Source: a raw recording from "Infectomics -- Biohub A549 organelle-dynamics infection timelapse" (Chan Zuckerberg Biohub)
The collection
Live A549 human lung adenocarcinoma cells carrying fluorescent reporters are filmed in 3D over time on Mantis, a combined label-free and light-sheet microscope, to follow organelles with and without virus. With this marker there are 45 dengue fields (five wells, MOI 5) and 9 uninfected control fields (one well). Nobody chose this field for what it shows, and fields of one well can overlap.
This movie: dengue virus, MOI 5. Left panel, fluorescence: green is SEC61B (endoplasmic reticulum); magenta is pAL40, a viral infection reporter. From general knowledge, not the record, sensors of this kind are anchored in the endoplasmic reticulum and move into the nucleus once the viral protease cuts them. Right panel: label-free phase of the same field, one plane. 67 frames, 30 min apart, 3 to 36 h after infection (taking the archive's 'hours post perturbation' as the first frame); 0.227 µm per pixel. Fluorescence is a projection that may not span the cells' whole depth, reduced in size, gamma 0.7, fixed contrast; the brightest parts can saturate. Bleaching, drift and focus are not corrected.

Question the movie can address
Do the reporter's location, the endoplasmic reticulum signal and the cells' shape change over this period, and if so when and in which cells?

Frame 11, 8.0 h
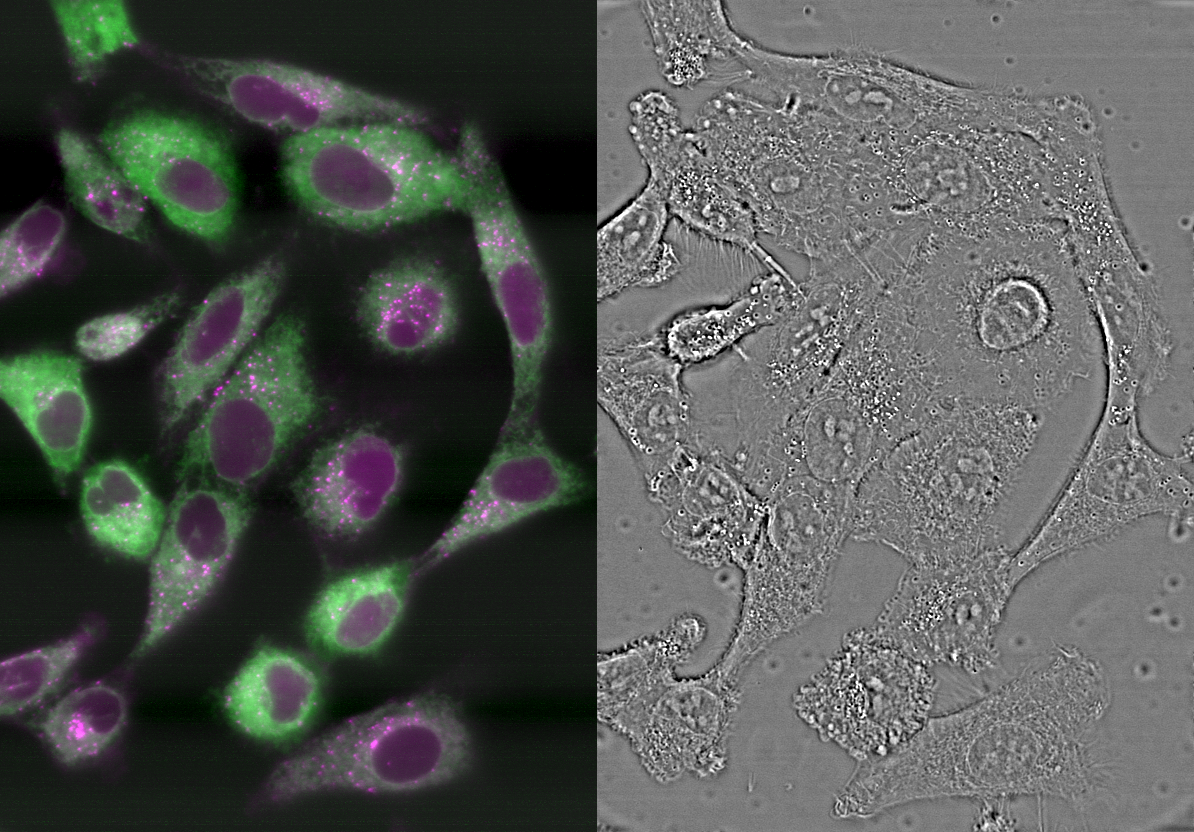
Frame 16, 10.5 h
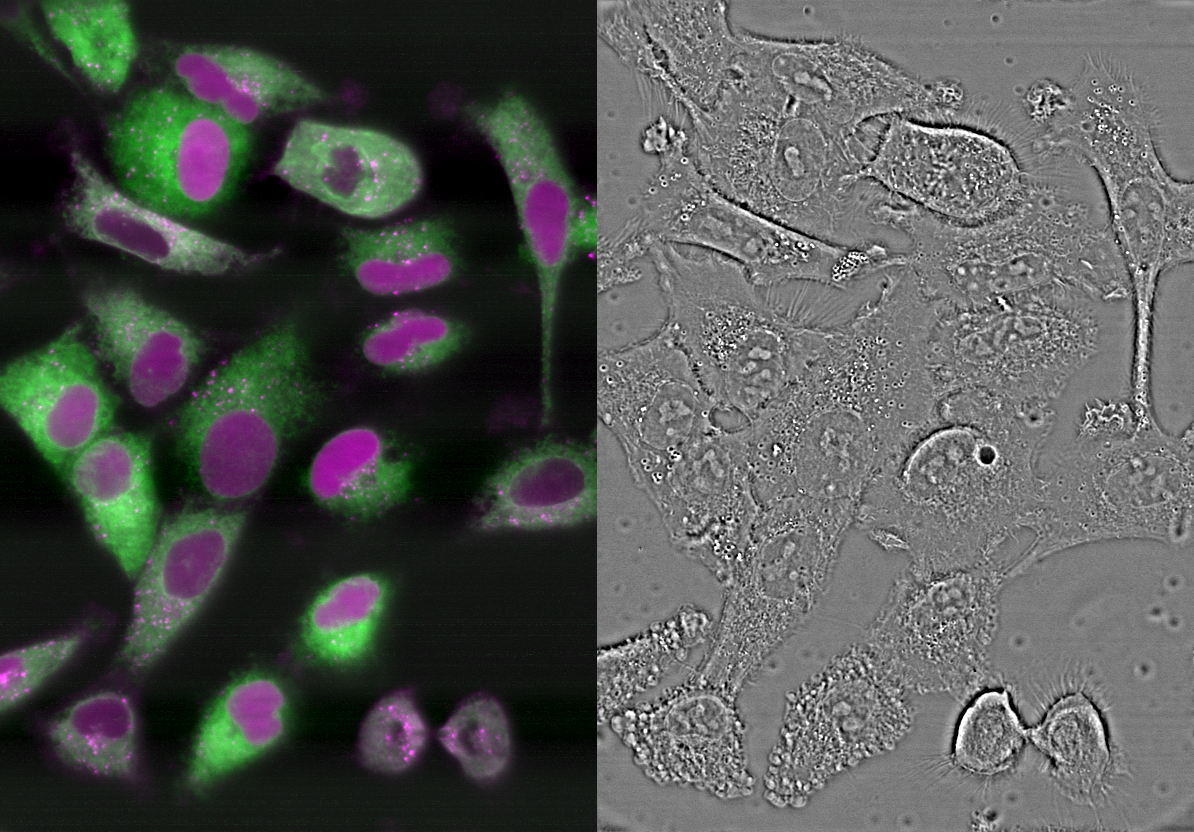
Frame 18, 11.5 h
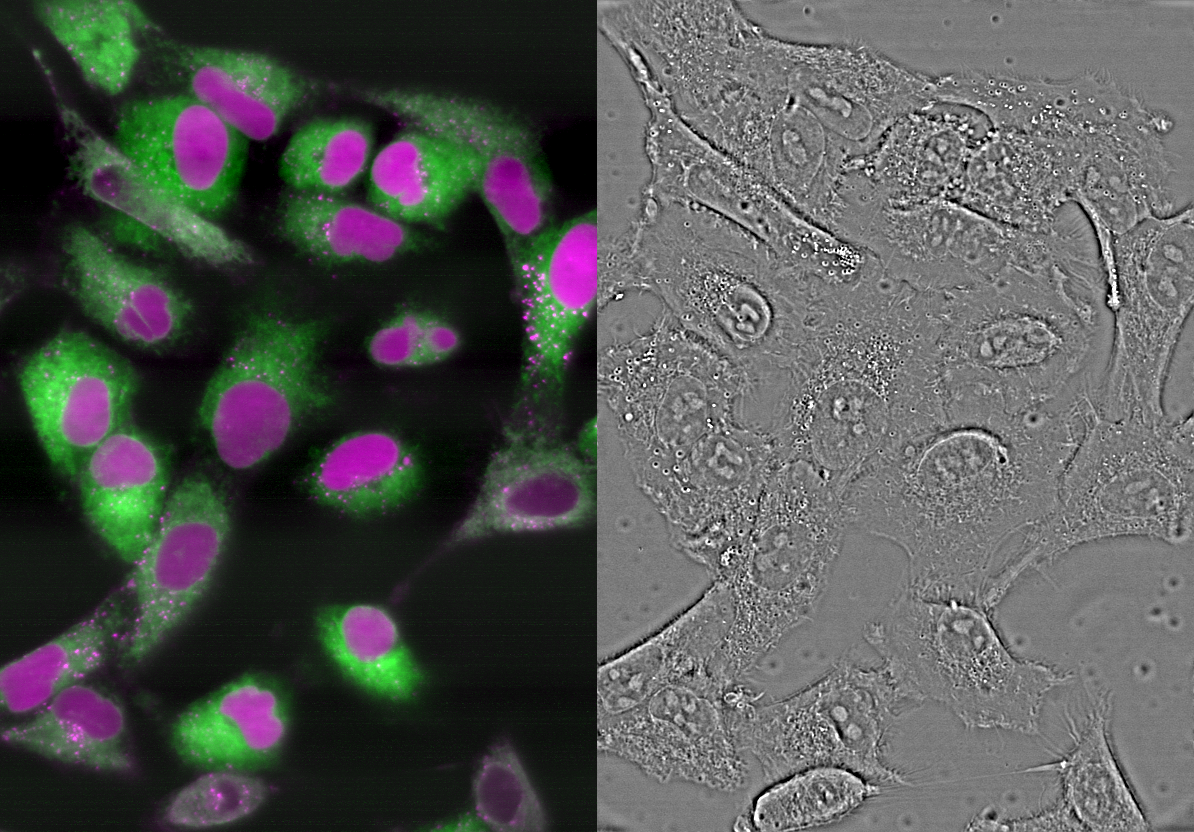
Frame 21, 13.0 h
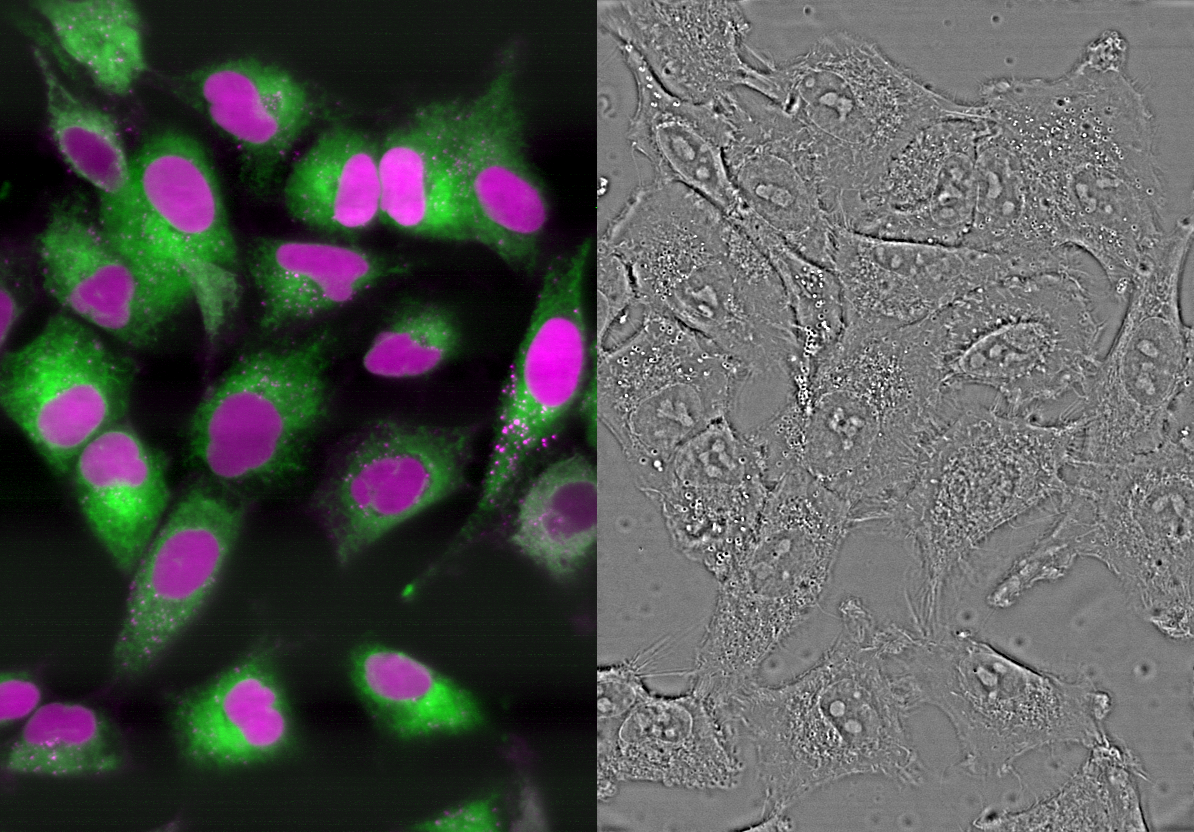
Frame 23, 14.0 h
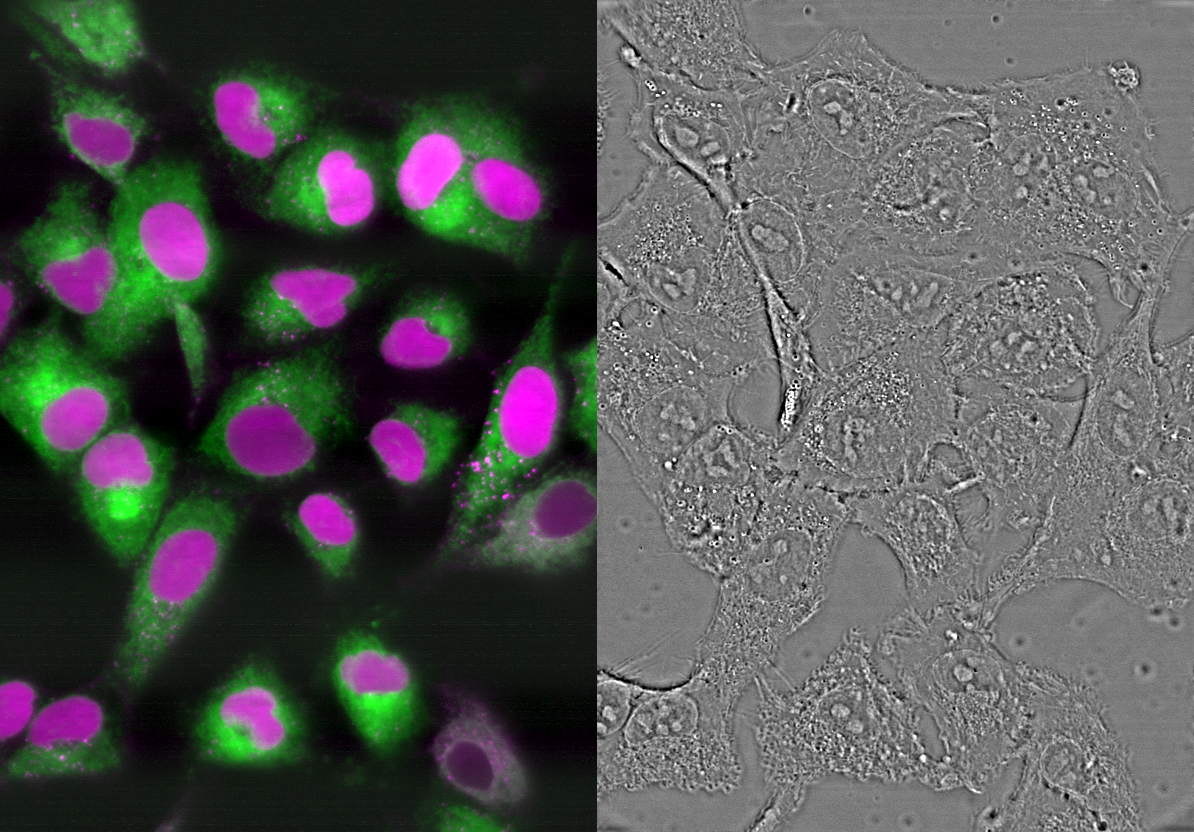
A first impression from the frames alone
Two sisters run a whole cell cycle, birth to next mitosis, while their reporter becomes nuclear, and all four daughters are alive at 36 h. Seen: the left SEC61B-bright cell divides at about 7.0 h, before clear reporter conversion. Its daughters stay side by side and gain nuclear pAL40 by 10.5 h. The upper one divides at about 25.0-26.0 h and the lower, crescent-ER one at about 31.0-32.0 h. Both sets of daughters regain nuclear pAL40 and remain intact at 36 h. The intervals are therefore about 18.5 and 25 h, close to ordinary A549 doubling from general knowledge. Other cells only show mitosis some hours after conversion; here most of the cycle, so probably S phase as well, was completed with the viral protease apparently active. That is unexpected if dengue imposes a general arrest. Inference: some productively cleaving cells tolerate infection with almost no cell-cycle cost.

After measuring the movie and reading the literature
Some dengue-infected cells complete full cell cycles
In one dengue-infected dish, two sister lung cancer cells whose infection reporter had moved into the nucleus each divided again 19 and 25 hours after birth; of nine newborn cells followed in that field four divided, three did not and two died.

What could not be tested comes first: there is no viral RNA or protein stain, no S-phase marker and no measure of continuing cleavage, and lineages were not sampled over all fields. The result is about reporter-positive cells in one field.

There, the first reader's lineage is real. A SEC61B-bright cell rounds at 6.5 h and is two daughters at 7.0 h. They stay in contact. The upper is two cells by 26.0 h and the lower by 32.0 h: 19 and 25 h. All four granddaughters are intact at 36 h, though one has a bent nucleus and the later pair was seen for only 4 h.

The reporter entered the nucleus early in this cycle. Its nuclear-to-cytoplasmic ratio passed 1 about 2.5-3 h after birth, was near 4 at 11.5 h and near 8 until each nuclear envelope broke down. In 0 of 2 uninfected fields did it become nuclear, even after mitosis, so neither division nor the projection explains it. S phase after conversion is inferred from timing; nuclear area did not help. A lasting nuclear reporter could also outlive an aborted infection.

A second pair at the field's edge, less secure, divided after about 23 and 26 h, one member having converted only by about 17 h. But of nine newborns followed in the field, four divided, three stayed undivided (two for at least 29.5 h) and two died. Other births were not followed, so this is not a rate. In A4 converted cells also divide, but no full lineage was shown in either other infected movie.

'Almost no cost' is therefore not supported. Late mitoses looked fewer in infected fields than in controls, by unblinded counts without denominators. Against a clear cost, one control pair also went about 25 h undivided, while four roughly tracked control intervals were about 18-22 h. The 19 h interval is ordinary; slowing in the others cannot be judged.

The most supported reading is heterogeneity without obligatory arrest. No paper accompanies the record. The nearest opened study filmed a similar dengue reporter in U2OS cells for about a day, without treating host division in the passages read. Zika-infected progenitor cultures were filmed dividing abnormally, and a continuously dengue-infected line appears in print (unopened). That infected cells can divide is thus expected; what remains is the timing of a whole cycle in reporter-positive cells.

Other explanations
1. Selection of fast survivors, with an average cost in the rest. For: 5 of 9 followed cells failed to divide, apparently fewer late mitoses. Against as a complete account of a cost: non-dividing cells in controls too. About 60%; compatible with the claim.
2. Early cleavage followed by abortive or cleared infection, the nuclear reporter persisting as a memory. For: no viral marker; a released nuclear protein could persist and be inherited. Against: cytoplasmic reporter stays low for about 15-20 h, suggestive only. About 20-25%.
3. Reporter nuclear because of mitosis, stress or leak. Against: 0 of 2 control fields, which contain many divisions. Under 3%.
4. Track swap. Focal pair: continuous contact, under 3%. Edge pair: about 10%.
5. High SEC61B expression makes cells resistant. Against: another SEC61B-bright pair never divided and a third bright family died. Under 10%.
6. Imaging artefact. The depth projection could lay cytoplasmic reporter over the nucleus, but the same projection leaves control nuclei dark and cannot give a ratio near 8. It could hide ER or reporter outside the imaged depth. Two separate nuclei and phase rounding make a false division unlikely. 30 min sampling limits precision only. Under 3%.

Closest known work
Nearest opened: PMC9640912, an ER-anchored dengue protease reporter with an ER marker in live U2OS cells. Same: translocation only in infected cells, starting about 8 h, half-maximum about 14 h; perinuclear ER signal rises. Differs: 20-24 h of imaging; the passages read do not treat host-cell division.
PMC5180086 (opened by keyword): Zika in human neural progenitors; Ki-67 about halved; live imaging shows abnormal mitoses, with some progeny dying and others surviving. Same: cells in flavivirus-infected cultures still divide, at a cost. Differs: virus, cell type, and no birth-to-division intervals tied to an infection reporter in the passages read.
PMC12234473 (not opened; title and abstract opening): continuous dengue infection in a stable cell line, implying that infected cells can proliferate.
PMC10310799 (not opened): 30-day dengue infection of cord-blood stem cells. PMC3360651 (not opened): RSV matrix protein arrests A549 cells, a contrast.
Left as new: birth-to-division times of acutely infected, reporter-positive A549 cells. Ten searches (26, 27, 29, 30, 32-36, 38) found none, which is not proof of absence.

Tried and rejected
An apparent 13.5 h interval in well A4 (divisions at frames 14 and 41) was rejected: the frame-41 divider is a different cell already present at frame 1. Nuclear area as an S-phase proxy was uninformative and did not show growth to a doubled size: 142-175 square micrometres in the upper sister, 132-186 in the lower, falling before mitosis. The nucleus tracker lost each cell at nuclear breakdown (frames 45 and 57), as expected. SEC61B brightness as a marker of resistance was rejected by non-dividing and dying bright families. No division rate was calculated: fields are open-edged and counts were unblinded and by eye. Control frame 56 in field A_2_001000 has partial signal loss and was not used.

